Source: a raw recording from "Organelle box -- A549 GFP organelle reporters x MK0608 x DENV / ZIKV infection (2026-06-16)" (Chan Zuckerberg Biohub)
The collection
Live human lung adenocarcinoma A549 cells, each well with one GFP organelle marker and one mCherry virus reporter, are filmed with or without dengue or Zika virus, and with MK-0608 (an inhibitor of viral genome replication) or DMSO. With this marker, the wells are uninfected or Zika-infected, each with DMSO or drug.

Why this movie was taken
It is one of seven fields of the uninfected, 30 uM MK-0608 condition, a drug control without virus. Top left: GFP-SEC61B (endoplasmic reticulum). Top right: label-free phase, one plane, reconstructed from brightfield. Bottom left: mCherry pAL17, a ZIKV translocation sensor; from general knowledge, such sensors are held at the ER and enter the nucleus once cut by the viral protease. Bottom right: merge, GFP green, mCherry magenta. Spinning-disk confocal, 0.353 µm per pixel. Only 4 frames, at 0, 6, 12 and 18 h after the first; cells can move, divide or detach unseen between them. GFP is a maximum projection that may not span the whole cell depth. Fluorescence is reduced in size, gamma 0.7, fixed contrast; bright parts can saturate. Bleaching, drift and focus are uncorrected. Fields of one well may overlap and are not independent replicates.

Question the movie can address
How do the ER marker, the sensor's location and the cells look over 18 h with drug but no virus?

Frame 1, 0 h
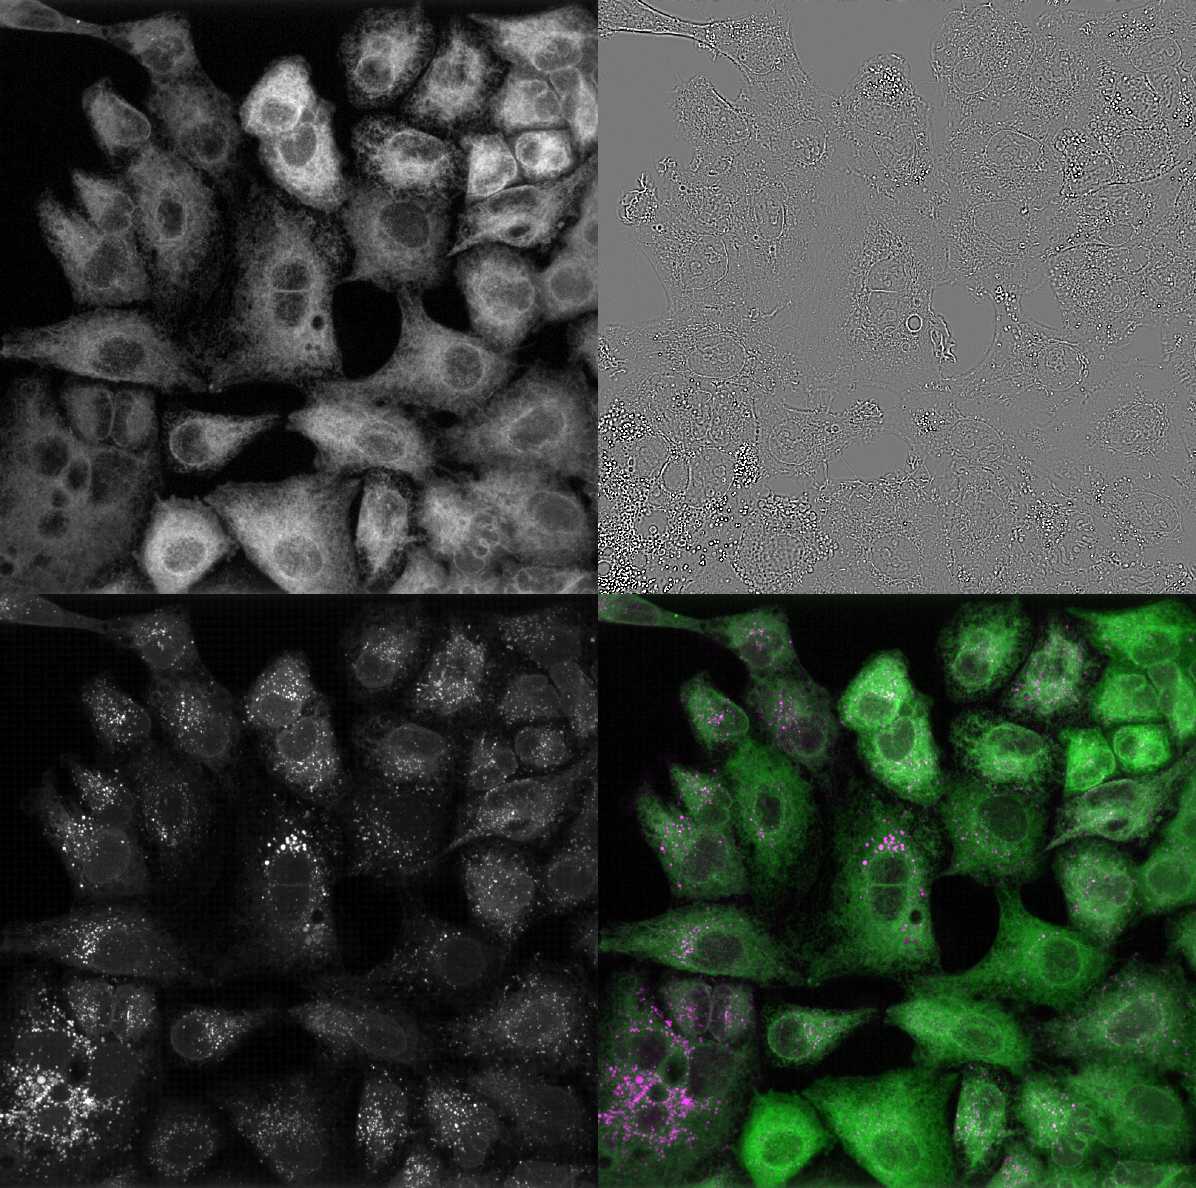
These A549 lung carcinoma cells carry GFP on SEC61B, a subunit of the translocon through which new proteins enter the ER, so the marker outlines the ER and the nuclear envelope continuous with it. The ZIKV sensor should stay tethered to the ER unless viral protease cuts it and frees mCherry to enter the nucleus, as in a related flavivirus reporter [PMC9640912]. MK-0608 is a nucleoside analogue aimed at the viral RNA polymerase; with no virus here, the movie asks whether cells under drug keep normal ER, intact sensor and good health.

At the start the cells are spread and mostly touching, with a fine ER meshwork reaching their edges and clear nuclear rims. SEC61B level varies between neighbours, probably from uneven expression. The dim part of the sensor follows the same meshwork and nuclear rims as SEC61B, as an ER-tethered protein should, and nuclei typically hold about 0.7 of the nearby cytoplasmic level. The sensor also forms bright puncta, often clustered beside the nucleus, with no comparable SEC61B spots. These are probably lysosomes, where mCherry resists acid and proteases [PMC10085801], though autofluorescence could contribute.

Some cells are already abnormal: a central cell has two nuclei pressed together, suggesting failed cytokinesis, and a cell near the lower edge has a multilobed nucleus. A very large, granular cell has several ER-free compartments and abundant puncta. The biggest compartments carry sensor at the level of other nuclei, and some contain nucleolus-like bodies in phase, so it is probably multinucleate; another excludes both proteins, as a vacuole would. Binucleate and lobed cells also occur in uninfected DMSO fields, so they need not be drug effects.

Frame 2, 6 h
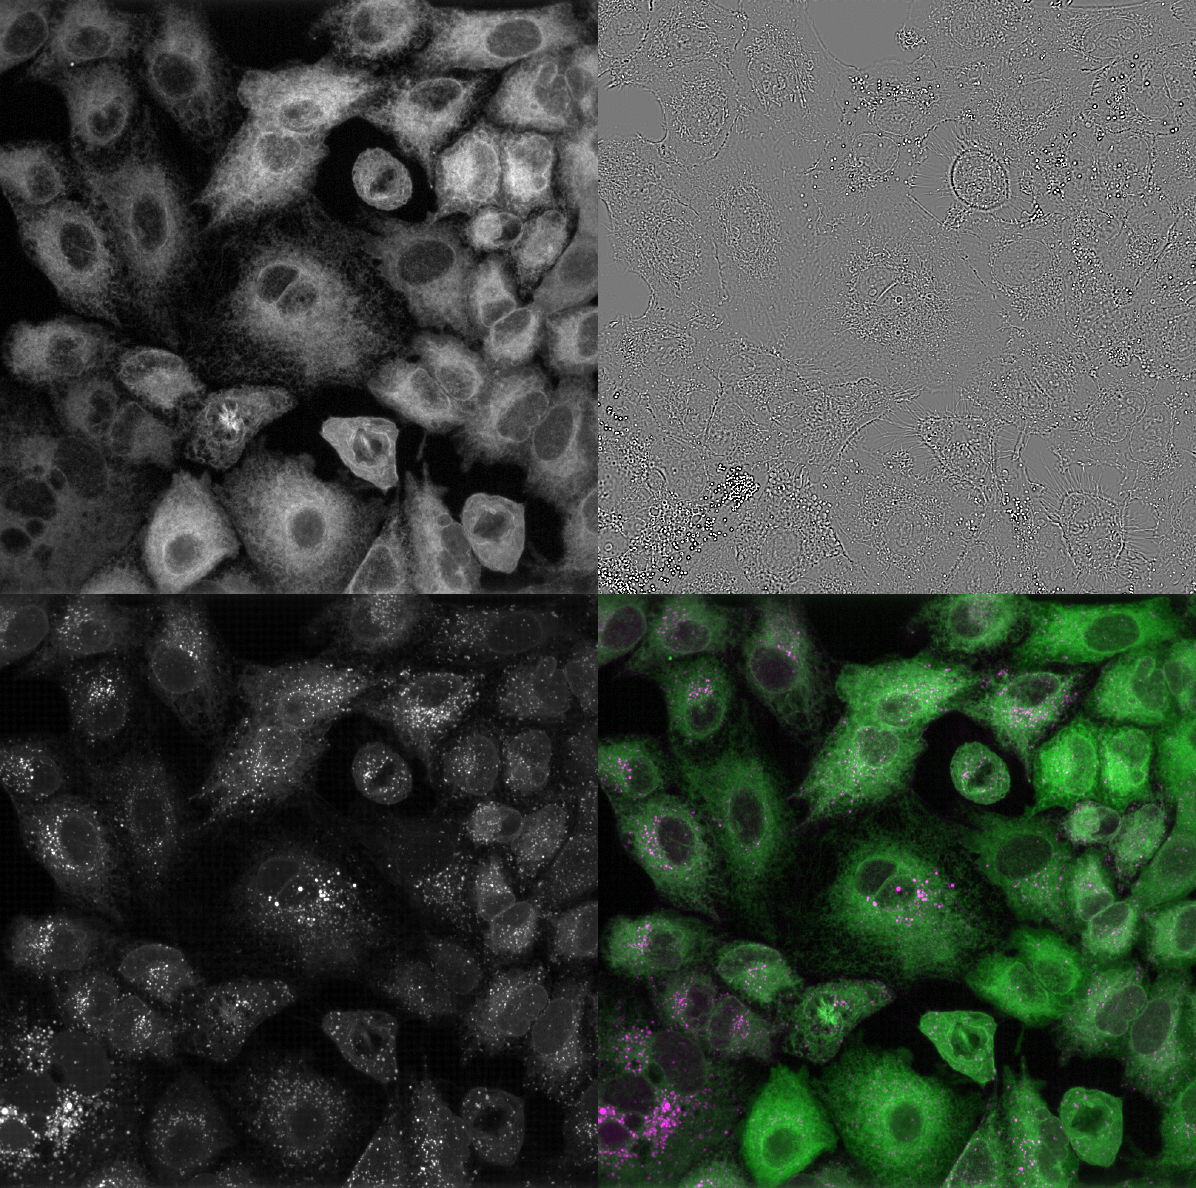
The cells are still moving and probably dividing under MK-0608. One cell, newly rounded in phase with a bare gap around it, has lost its nuclear rim. A dark band excluding both SEC61B and sensor crosses its middle, which is what a metaphase plate would do once the nuclear envelope merges into the ER. Two flatter cells lower down have similar ER-free central regions, one enclosing a spindle-shaped ER strip. All three are ringed by fine retraction fibres in phase, left as a cell pulls its margin in for mitosis, so all are probably mitotic, though no chromosome marker confirms it. A fourth cell has a star-like ER aggregate and no clear nucleus but has not rounded; it could be an abnormal mitosis or stressed, reorganised ER.

The central cell still has two apposed nuclei, making stable binucleation likelier than late cytokinesis. It has spread, showing a fine peripheral ER network, and its puncta now lie on the other side of the nuclei. The giant cell keeps its nucleus-like compartments, holes and puncta. Interphase nuclei remain low in mCherry, typically about two thirds of the nearby cytoplasm as at 0 h, so the sensor still gives no sign of cleavage.

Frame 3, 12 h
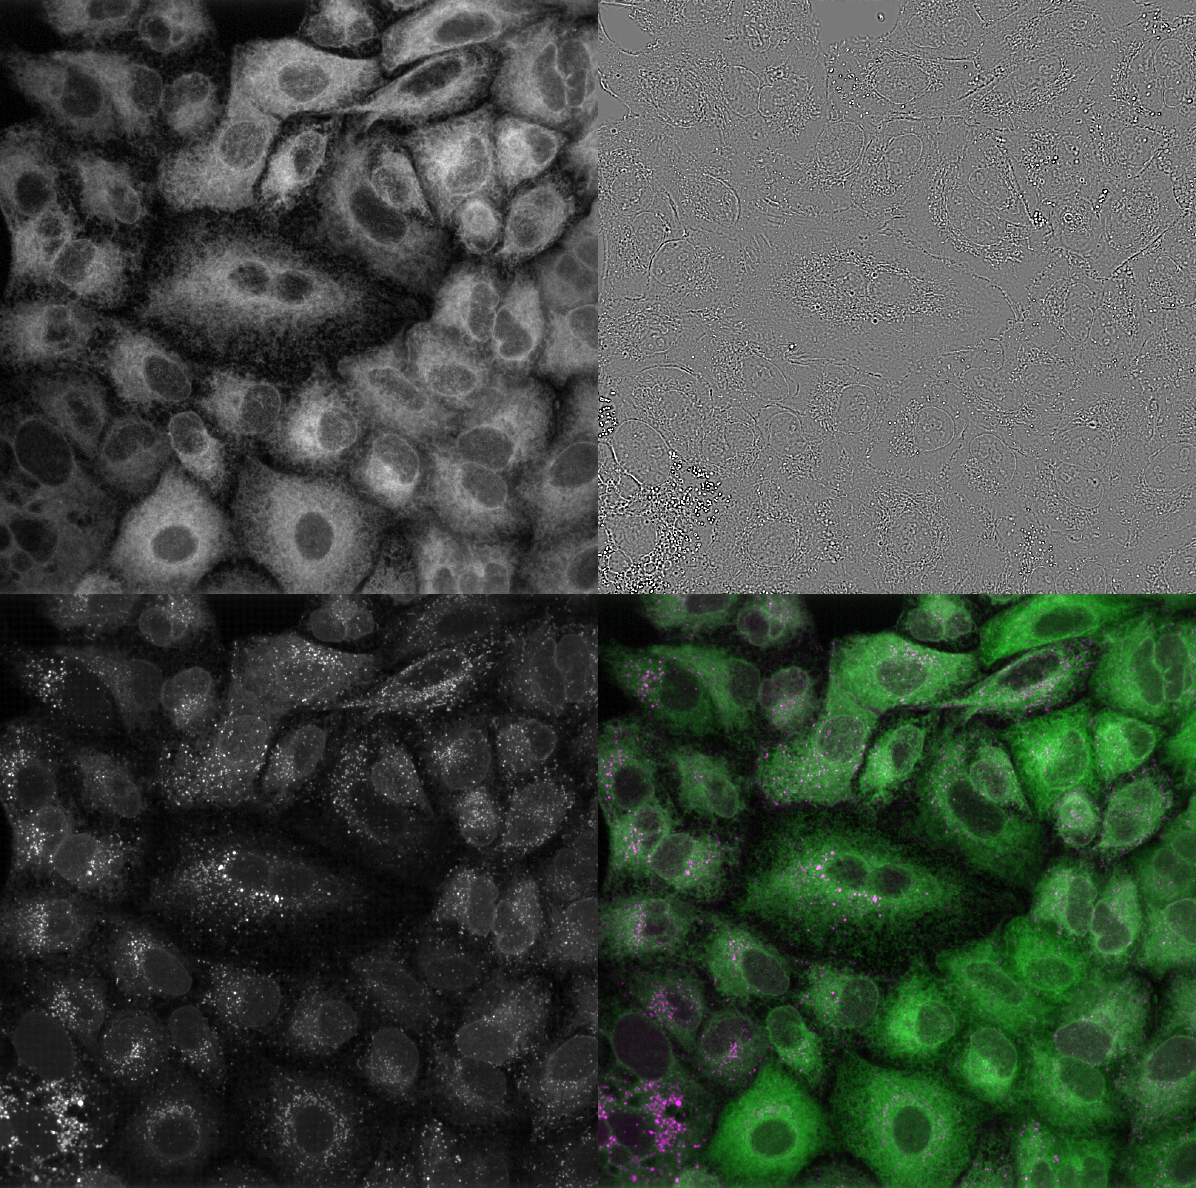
The cells that looked mitotic at 6 h have left mitosis under MK-0608, and most have probably divided. No cell now shows an ER-free central band, and the rounded cell and its bare surround are gone. Where the brightest flat mitotic candidate sat, two similar cells each have a complete SEC61B rim, as daughters would once ER membrane has rewrapped the chromosomes. The star-like ER aggregate has also gone, with small single-nucleus cells nearby. That is compatible with division, but ER that reorganised and then recovered, or a cell that moved away, would look the same. Six-hour gaps prevent certain lineage tracing. Spreading, division and migration have filled most of the open space, which falls from roughly 13% of the field at 6 h to 3%; uninfected DMSO fields also close up over this interval.

The central cell remains binucleate but has elongated, with puncta now lining its nuclei. The giant cell persists with dense puncta, and its largest compartments show a SEC61B rim and a smooth phase outline, supporting nuclei. Nuclear mCherry is no higher than before, typically about 0.6 of the nearby cytoplasm. The few nuclei that reach cytoplasmic level also carry more GFP haze, so that signal probably comes from ER above or below them; no nucleus shows the strong accumulation expected from cleavage.

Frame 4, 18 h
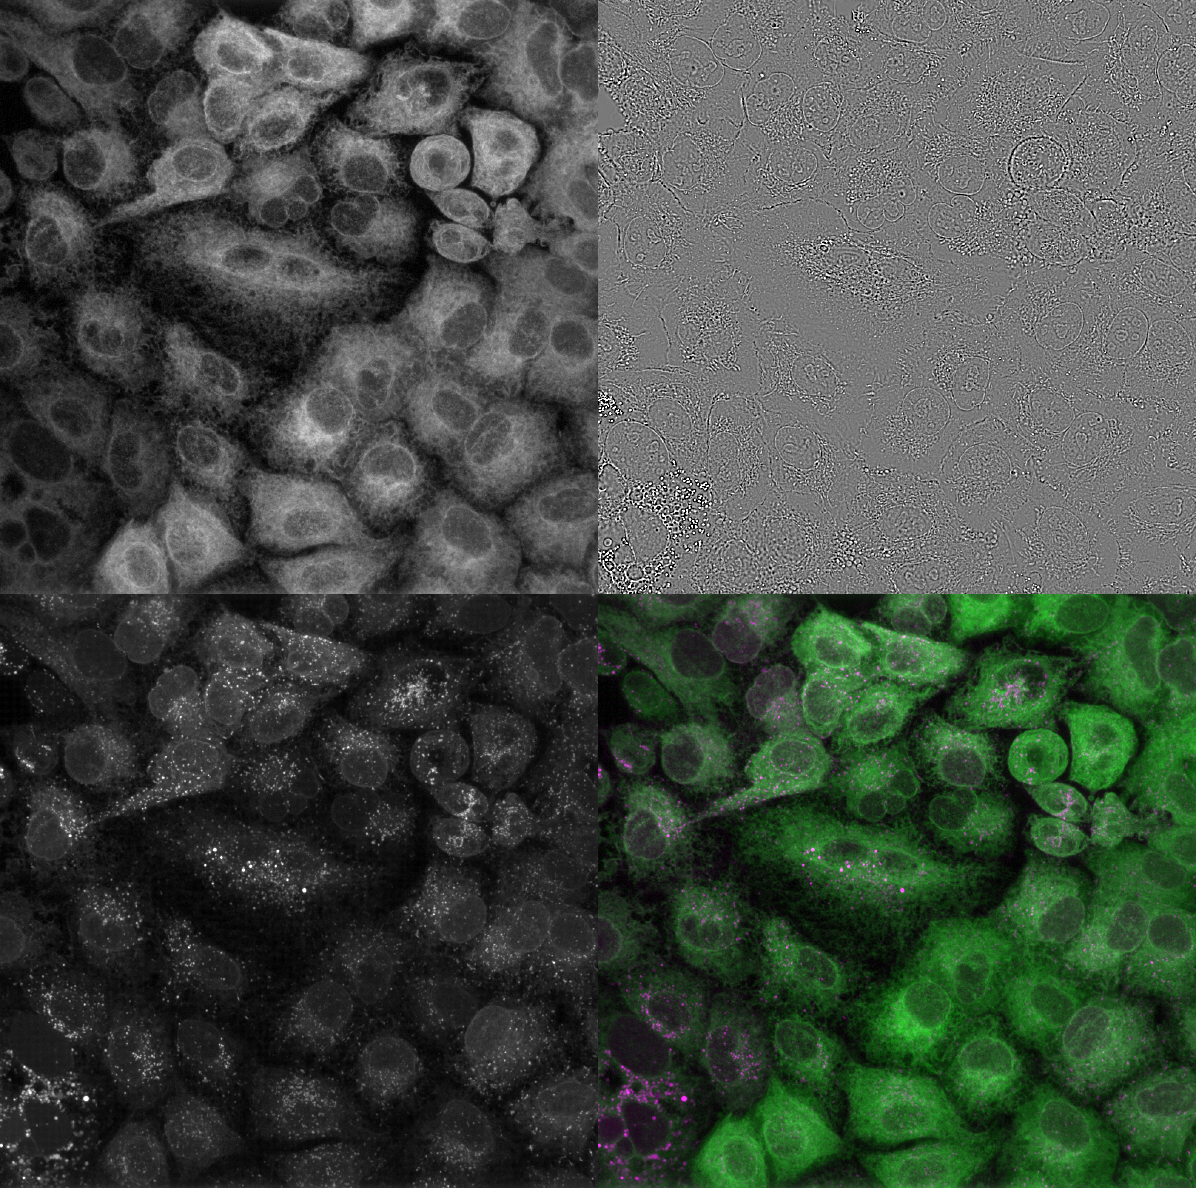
The culture is still dividing after 18 h under MK-0608. One cell has rounded up, with a sharp phase outline, no nuclear rim and ER packed around a central zone that excludes both SEC61B and sensor, which fits mitosis. Its neighbour has two ER-poor patches without clear rims and may be in mitosis too. Just below, two small, rimmed cells face each other with puncta gathered on their adjoining sides, probably recent daughters. Two strong SEC61B expressers near the lower edge now appear as two matched pairs. Above the central cell, two neighbours that were unusually rich in diffuse sensor have given way to four cells with that same high level, again suggesting divisions between frames.

A few cells look irregular. One beside the new daughters has a ragged, blebbed outline, so it could be dying or respreading after mitosis. Another has several rimmed nuclear lobes, possibly from faulty chromosome segregation, but lobed nuclei were already present at 0 h and are common in a DMSO field, so the drug need not be the cause. A flat cell carries bright ER tufts beside its apparent nucleus, so a tufted ER like that seen at 6 h need not mean mitosis.

The central cell stays binucleate, its nuclei now slightly apart, and the giant cell persists. Interphase nuclei still typically hold about two thirds of the cytoplasmic mCherry, so the sensor appears uncleaved throughout, as expected without virus. Zika-infected DMSO cells at the same time reach over four times cytoplasmic level in some nuclei, so the sensor would have shown strong cleavage.

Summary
SEC61B, a translocon subunit, marks the ER and its continuation around the nucleus; the sensor should free mCherry to enter the nucleus only when viral protease cuts it. At 0 h, under MK-0608, the A549 cells are spread, with fine ER networks and clear nuclear rims. The dim sensor follows the ER and nuclear rims, with added bright puncta that lack matching SEC61B spots and are probably lysosomal. At 6 h one rounded cell and two flatter ones, all with retraction fibres, have ER-free central zones, as expected when the nuclear envelope merges into the ER during mitosis. By 12 h these figures have gone, rimmed cells occupy their places, and cells have filled most gaps. At 18 h another cell has rounded, two small facing cells look like recent daughters, and groups matched in SEC61B or sensor level suggest further divisions. Throughout, a central binucleate cell and a giant, puncta-rich, probably multinucleate cell persist. Open space falls from about 20% to 3% of the field. Six-hour gaps leave most divisions inferred, and migration may also have changed local cell numbers.

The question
With drug but no virus, most interphase cells keep a reticular ER and intact nuclear rims in all four frames. The sensor stays on the ER and in puncta: in about 20 nuclei sampled per frame, median nuclear mCherry is 0.6 to 0.7 of nearby cytoplasm with no rise over 18 h. A few nuclei match or slightly exceed their cytoplasm, usually under more SEC61B haze, so trace nuclear mCherry cannot be excluded. In a Zika-infected DMSO field, some nuclei exceed four times cytoplasm by 18 h and bright ER masses form beside many nuclei; neither appears here. The cells move and apparently divide (6 and 18 h), with a ragged cell at 18 h and lobed nuclei from 0 h. Two uninfected DMSO fields also fill their gaps and contain binucleate or lobed cells, so no clear drug effect is visible. The movie answers the descriptive question clearly at this coarse sampling. It answers only partly whether the drug is harmless, since that needs counts across many fields and wells.

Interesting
1. The central cell keeps two nuclei for 18 h. They are pressed together at 0 h and visibly separated at 18 h, while its puncta change sides. Binucleation is clear; failed cytokinesis or cell fusion are possible origins. A similar binucleate cell lasts 18 h in a DMSO field, so the drug is not required. Faster imaging with DNA and membrane markers, beginning before binucleation, would distinguish the origins.

2. The giant cell retains large ER-free compartments and dense puncta. The largest are probably nuclei: they hold sensor at the level of other nuclei, and several show SEC61B rims, phase outlines or nucleolus-like bodies. Others exclude both proteins and are probably vacuoles. Multinucleation is likely; senescence is a guess. DNA, LAMP1 and senescence-associated β-galactosidase staining would help, with its frequency compared against DMSO.

3. The mCherry puncta have no comparable SEC61B enrichment, with GFP only about 10% above the surrounding ER. ER-phagy could deliver sensor to lysosomes, where mCherry outlasts many green fluorescent proteins [PMC10085801], but autofluorescence or aggregates could look similar. Lysosomal delivery is moderately likely; the ER-phagy route is a guess. Puncta also occur in the DMSO fields, so they do not need the drug. LysoTracker, bafilomycin, sensor-free cells and loss of ER-phagy receptors would test this. Bafilomycin should restore GFP in puncta only if SEC61B also enters them.

